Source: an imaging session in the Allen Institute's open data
# Quiet specialists at the top of mouse visual cortex

Eight seconds after the last stimulus of this experiment, five neurons in a mouse's primary visual cortex switched on. They had been quiet for about 95% or more of the preceding hour. Now they stayed active for 109 seconds, until the microscope stopped, and together produced half of the summed signal of 417 cells. Their few earlier responses hint at the cause: when shown gratings, four of the five had singled out the same pattern of horizontal stripes.

These cells are an extreme case of how much of the population behaved. The shallowest excitatory neurons of this cortex were nearly silent until something specific appeared, and then they answered strongly and dependably. Each kind of stimulus called up its own small group.

## The circuit and the experiment

Layer 2/3 of primary visual cortex receives input from layer 4 and the thalamus, combines it with input from neighbouring cells and higher areas, and sends the result on through the cortex. This session sampled its upper edge, where the cell-poor layer 1 gives way to layer 2. Earlier work in anaesthetised mice found that the share of cells responding to gratings nearly doubles from superficial layer 2 down to layer 4 (O'Herron et al., 2020, eNeuro). The cells here lie shallower than any in that study.

The mouse was a male of three and a half months whose excitatory neurons made the calcium indicator GCaMP6s. Six planes, 50 to 130 µm deep, were imaged six times a second. The 551 outlined cell bodies amounted to 417 neurons once repeat sightings were merged, and 378 of them lay at 98 µm or deeper. Activity is given as ΔF/F, the fractional rise in fluorescence, with the glow of surrounding tissue subtracted. A value of 1 is roughly a doubling.

The mouse had no task and ran 29% of the time. It saw five families of stimuli: full-screen drifting gratings, the same gratings in a patch, sparse light and dark spots, 118 photographs, and a 30-second film shown 30 times. It also saw a rapid loop of 12 of the photographs and five minutes of plain grey. Responses to spots and photographs followed the logged onsets by 0.2 to 0.3 seconds, so the clocks agree. A cell counts as "driven" by a family if it responded more consistently than chance and its best response exceeded 0.2 on trials not used to choose that stimulus.

## 1. Five cells were most active after the protocol ended

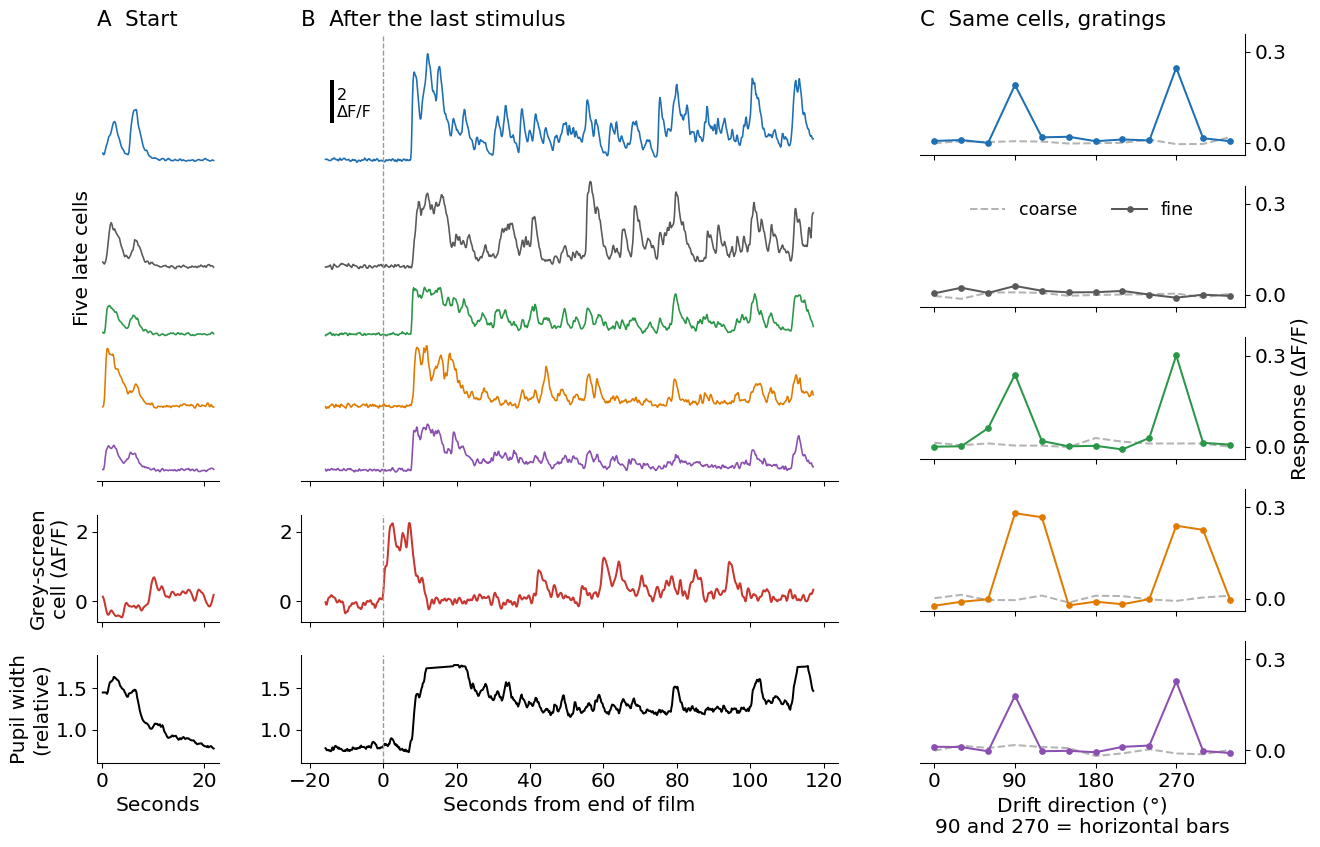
The five late cells (panel B) averaged 2.5 ΔF/F in their first ten seconds and still held 1.0 in the last thirty. Each was active for 83 to 100% of this period, against 0.4 to 5.5% of the protocol. About eight others joined in more weakly, the strongest not far behind the five, but the median neuron did not change. The five were scattered across the field and over four depths, and the tissue around them brightened by only 2%, so neither stray light nor a shift of the brain is a likely cause.

The pupil widened by about two thirds at the same time, as it would if the screen had dimmed, and at its peak it was wider than at any point in the protocol. Ordinary arousal does not explain the cells. They remained active after the pupil had settled, whereas during more than eight minutes of similarly wide pupils earlier in the hour they averaged 0.03. All five were also among the eight most active cells in the first seven seconds of the recording, and they fell silent as the pupil then constricted (panel A). The same outside condition may have held before and after the protocol.

They might pass for darkness detectors, but their tuning suggests otherwise (panel C, which averages the two grating sizes). Four responded to the finer grating, 0.08 cycles per degree, when its bars were horizontal, in either direction of drift. They ignored the coarser one. Only 11 of the 72 grating-driven cells had this preference, so four out of four is unlikely by chance (about 1 in 250, allowing for any shared preference). At least three of the five became active together on 18 occasions during gratings, and all 18 fell on these two of the 24 conditions. Gratings were nonetheless a weak stimulus, with best responses of 0.25 to 0.45, and two of the four answered a particular photograph far more strongly (1.3 and 2.0). The fifth cell was driven by nothing in the protocol.

What the screen showed at the end was not logged. My guess is a dim, static computer display with a horizontal edge or lines across these cells' receptive fields. If so, layer 2 cells can signal an unchanging contour for nearly two minutes. Their activity also rose and fell with the pupil (correlation 0.59), as if arousal were scaling a steady input. Orientation cannot be the whole story, however. The other seven cells with the same preference stayed nearly silent at the end, although three of them were active at the start. The exact position of an edge could account for that, but it could not be tested.

## 2. Each family of stimuli recruits a different minority

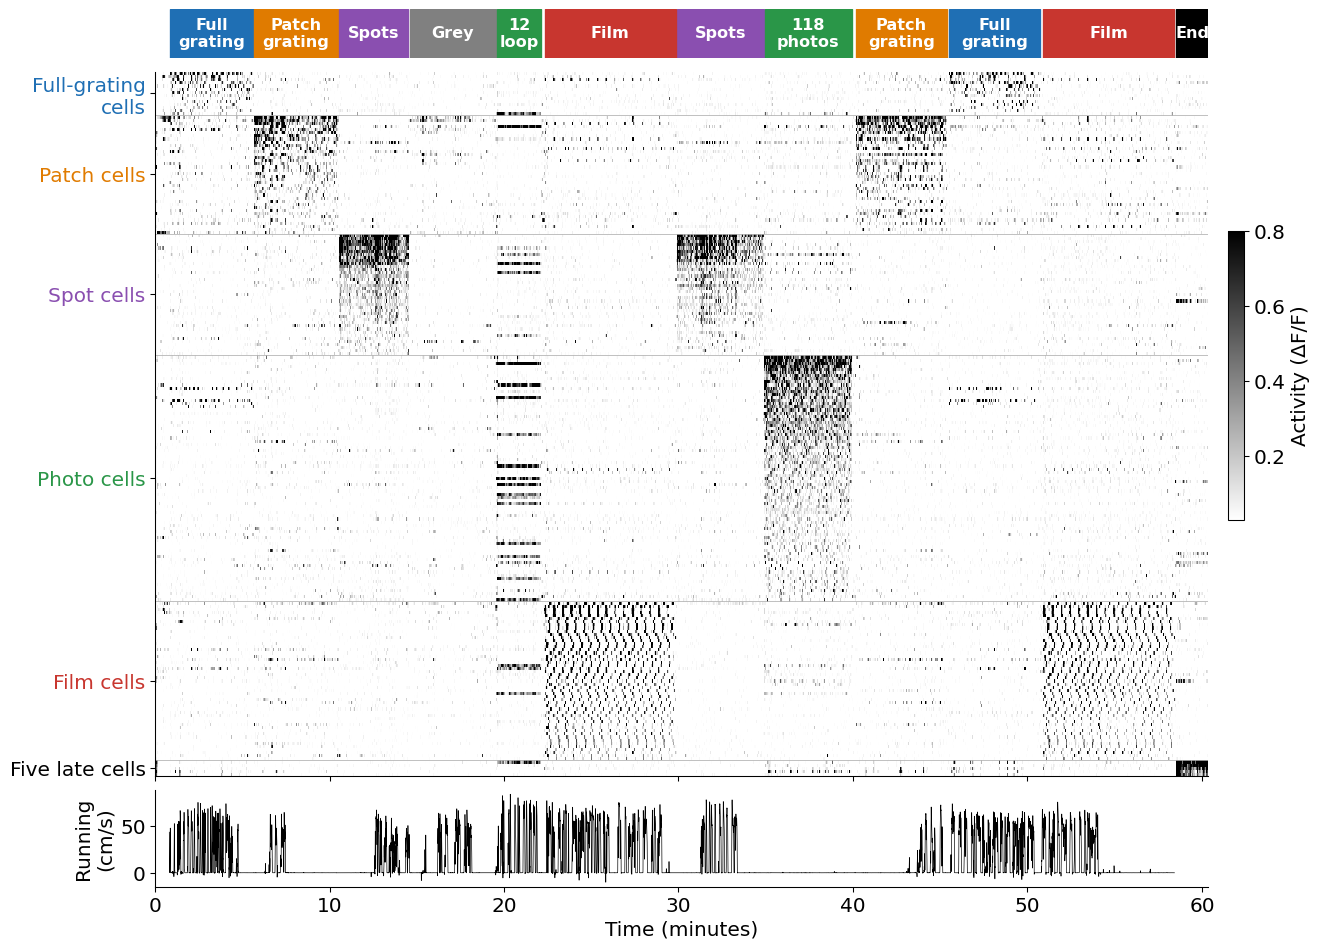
Each row in the figure is one of the more active cells, grouped by the family that excited it most during the first half of that family's trials. The second halves are therefore an independent test, and the same cells return in them.

Photographs drove 105 cells (25%), the film 85 (20%), full-screen gratings 44 (11%), patch gratings 35 (8%) and spots 22 (5%). In all, 242 cells (58%) were driven by something, and 198 of those by just one family. Of the 181 cells driven by photographs or film, 158 were not driven by any grating. These gratings, with one drift rate and two bar widths, would alone have made 83% of the population look unresponsive. Halving the response threshold raised the driven share to 74%, but seven in ten of those cells still belonged to one family.

Mean activity during one family predicted which cells would be active when that family returned, up to 45 minutes later, with correlations of 0.84 to 0.98. It said almost nothing about any other family (−0.12 to 0.17). The pattern held when only stationary periods were compared, so neither drift nor running created it.

The blocks in the figure look like cell types, but they need not be. If each family had drawn its cells at random, 59 cells would have belonged to two or more, and 44 did. That shortfall is statistically clear but modest, and it could arise because cells that never fire are hard to find in the images. The largest departure was between photographs and film, which shared 9 cells where chance predicts 21. These two differ in content and in timing, one changing abruptly three times a second and the other flowing.

The simplest mechanism is a high threshold. If each cell needs a particular conjunction of position, orientation, scale and timing, any limited stimulus set will satisfy a small and almost arbitrary subset. The indicator exaggerates this, because it reports bursts much better than single spikes.

## 3. The cells respond rarely but dependably

A typical photograph excited five cells, about 1% of the population. A typical photograph-driven cell gave more than half its best response to only two of the 118 pictures. Yet these cells answered their favourite on 86% of showings, and 56 of the 105 answered on all eight. Cells picked on the first four showings alone answered on 81% of the last four.

A typical film cell lit up for about two seconds of the thirty, much of that being the indicator's own decay, and did so on 93% of repeats. Its average time course was almost identical in two blocks half an hour apart (median correlation 0.98).

Preferences also survived a change of context. The 12-photograph loop drove 35 cells. About a quarter of an hour later the same pictures appeared among 106 others, and 31 of the 35 cells kept the same favourite of the twelve. The response was about as large as it had been in the loop when the mouse was still (0.65 against 0.68). These cells were therefore responding mainly to the picture, with little sign that its place in a predictable sequence mattered.

Sparseness here does not come from cells responding at random. The preferred input probably carries a cell well past threshold, while most other inputs leave it well short.

## 4. Changing a grating's size changes which cells respond

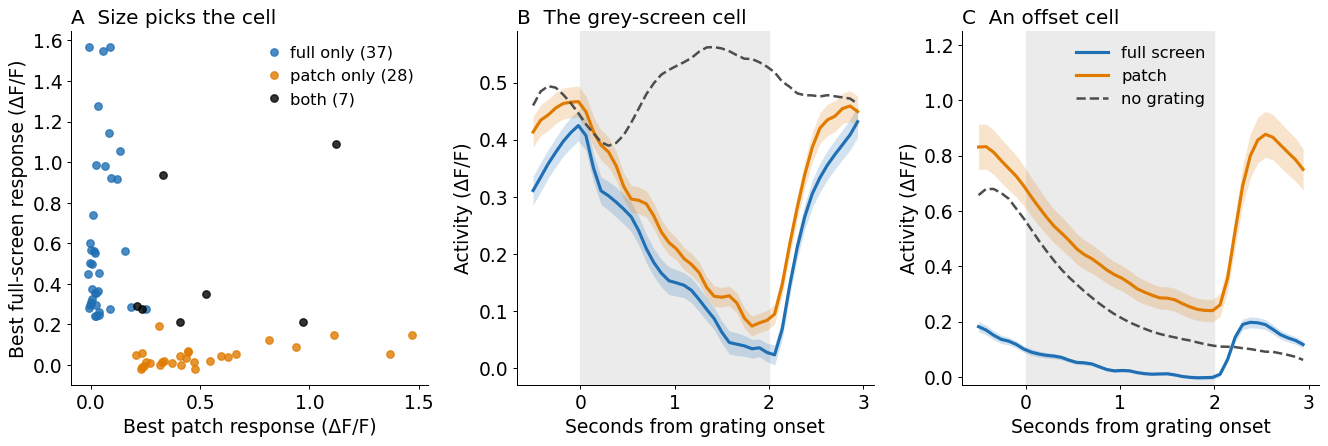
Grating-driven cells were sharply tuned, with responses to the perpendicular orientation of only 1 to 2% of their best. They were almost as particular about how much of the screen the grating covered. Of 72 cells, only seven were driven by both the patch and the full screen (panel A).

The 35 patch-driven cells lost a median of 91% of their response when their preferred grating filled the screen, and 29 lost more than half. The full screen contains the patch, so the likeliest cause is suppression by the added surround. In other work, somatostatin interneurons that pool activity over a wide stretch of cortex supply such suppression (Adesnik et al., 2012, Nature). Running has been reported to weaken it markedly (Ayaz et al., 2013, Current Biology). Here the loss remained above 90% in both running and stationary trials, although running trials were few. Strong suppression may be one reason why the shallowest cells look so unresponsive to full-screen gratings.

The reverse was also true: the 44 cells driven by the full screen lost 93% of their response with the patch. This has a duller possible explanation. The receptive fields mapped by spots clustered near the middle of the screen, whereas the patch was centred about 10° to the side and 10° below. Patch cells also lay more towards one side of the imaged field, as the cortical map of visual space would predict. Some full-screen cells may simply have been looking past the patch, and some patch cells may have been responding to its rim, which the full screen lacks.

## 5. One cell signals a blank screen, and a few signal endings

One neuron, 82 µm deep, behaved opposite to the rest (panel B above). It was continuously active on the grey screen, where its raw fluorescence was 2.1 times that during the film. Spots, photographs and film all shut it down, apart from occasional bursts. Gratings of both sizes suppressed it, and it recovered within the one-second gap between them. When a grating was omitted, it stayed on. At all five transitions from spots, photographs or film to grey, it rose by 0.9 to 1.8 ΔF/F within three seconds. Running lowered its activity on grey by about a quarter.

This cell is also a second witness to the end of the session. It came on when the film stopped and went off as the five late cells started, staying off for half a minute before partly recovering. That supports the idea that the screen had ceased to be plain grey.

Such "suppressed-by-contrast" cells are known in the retina and thalamus, and this one may inherit their signal. Cortical VIP interneurons can also be suppressed by high contrast (Millman et al., 2020, eLife). The genetic label should mark only excitatory cells, but a single stray interneuron cannot be excluded.

Six other cells responded when gratings ended, five of them weakly (under 0.2). The strongest (panel C) rose by 0.57 after a patch disappeared and by 0.17 after a full-screen grating. It did so after most directions, and did nothing at the corresponding time on blank trials. Its response to the patch's disappearance was about four times larger during running. Unlike the grey-screen cell, it was nearly silent on prolonged grey, so it marks a change. Endings were not its only trigger, since one photograph drove it to about 2. A rebound from inhibition would fit, as would a response to the sudden local change in brightness.

## 6. Arousal raises responses and lowers the background

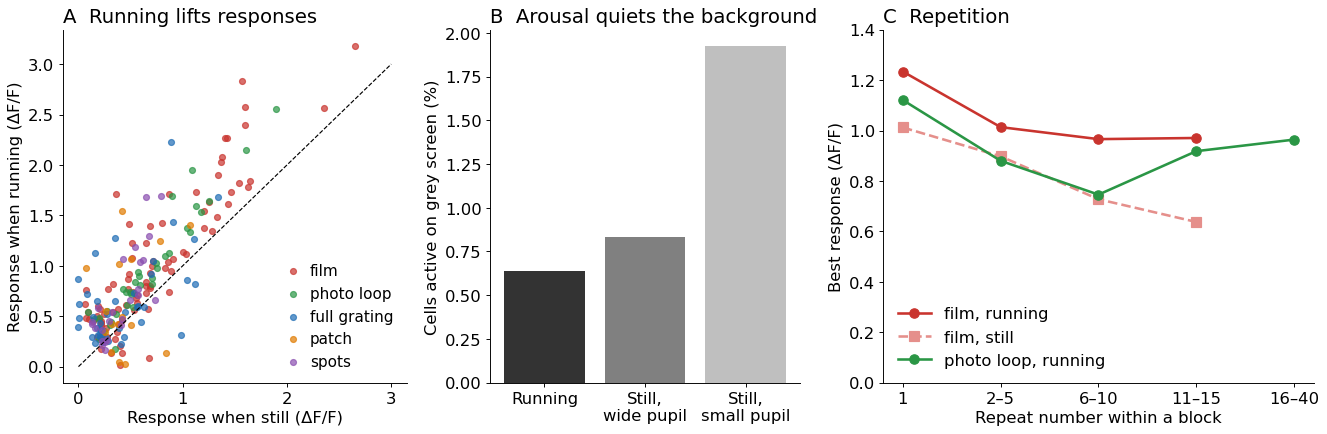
Running increased responses to every family by a similar factor, with medians between 1.4 and 1.6 (panel A). Photographs are represented by the loop, because the mouse sat through the full set. The increase appeared in 34 of 35 loop cells, 75 of 85 film cells and 38 of 44 full-screen grating cells. For the loop it was undiminished after allowing for eye position and elapsed time. For the film about half remained, partly because the mouse ran most during early repeats.

On the grey screen the effect reversed (panel B). At any moment, about 2% of cells were active when the mouse sat with a small pupil, 0.8% when it sat with a wide pupil, and 0.6% when it ran. Most of the drop thus came with pupil dilation, without locomotion. This rests on one five-minute period, and it differs from electrode recordings in which running raised spontaneous firing (Ayaz et al., 2013). Calcium imaging could be registering a loss of bursts rather than of spikes.

Running therefore did not simply add excitation. A plausible mechanism is that arousal suppresses the slow shared fluctuations that occasionally push a resting cell over threshold, while raising the gain of visual input.

The activity that remained on grey was thin. On average 1.2% of cells were active, against 7.6% during the photographs, and 185 cells (44%) showed no detectable event in five minutes. They included 59 of the 105 photograph cells. Even so, spontaneous activity carried a trace of visual tuning. Among cells active on grey, well-separated pairs with similar grating preferences had a mean correlation of 0.19, against 0.05 for unrelated pairs. The difference survived removal of the population-wide fluctuation. Similarity of film responses had no clear effect. Cells with similar responses are known to connect preferentially (Ding et al., 2025, Nature), and such wiring, or shared input, could produce this weak echo.

## 7. First showings are strongest, and film responses fade as the mouse settles

Over 15 consecutive showings, the film cells' best responses fell from 1.14 to 0.64. After 21 minutes of other stimuli they were back at 1.11, and then fell again to 0.62. The recovery rules out bleaching and argues against lasting familiarity. The mouse began both blocks mostly running and ended them still, however, and the fall differed between these states (panel C above). While it ran, responses dropped from 1.23 on the first showing to 1.01 on the next four and then nearly held, with 0.97 on the last five. While it sat, they kept sliding, from 0.90 on showings two to five to 0.64 on the last five, and its pupil narrowed by about a fifth.

The loop cells showed the same early step. Their response fell from 1.28 on the first pass to an average of 0.83 afterwards, with no lasting further decline over 40 passes, even though each picture returned every 3.8 seconds. In running trials alone the step was about a sixth, much as for the film. In an active mouse, then, repetition took most of its toll after a single showing, perhaps through quick, reversible adaptation or because the start of a new stimulus is briefly alerting. The slower slide at rest could reflect waning alertness, or a slow adaptation that running counteracts.

## What this patch of cortex appears to do

In this one mouse, the top of layer 2 described the visual scene with a few strongly active cells at a time. The stimulus decided which cells those were, while arousal and recent history mainly changed how strongly they responded. Two fifths of the cells were driven by nothing in the protocol. Some may be poorly measured or not visual, but one of them became the second most active cell in the field once the protocol was over. Others may likewise never have been shown what they respond to.

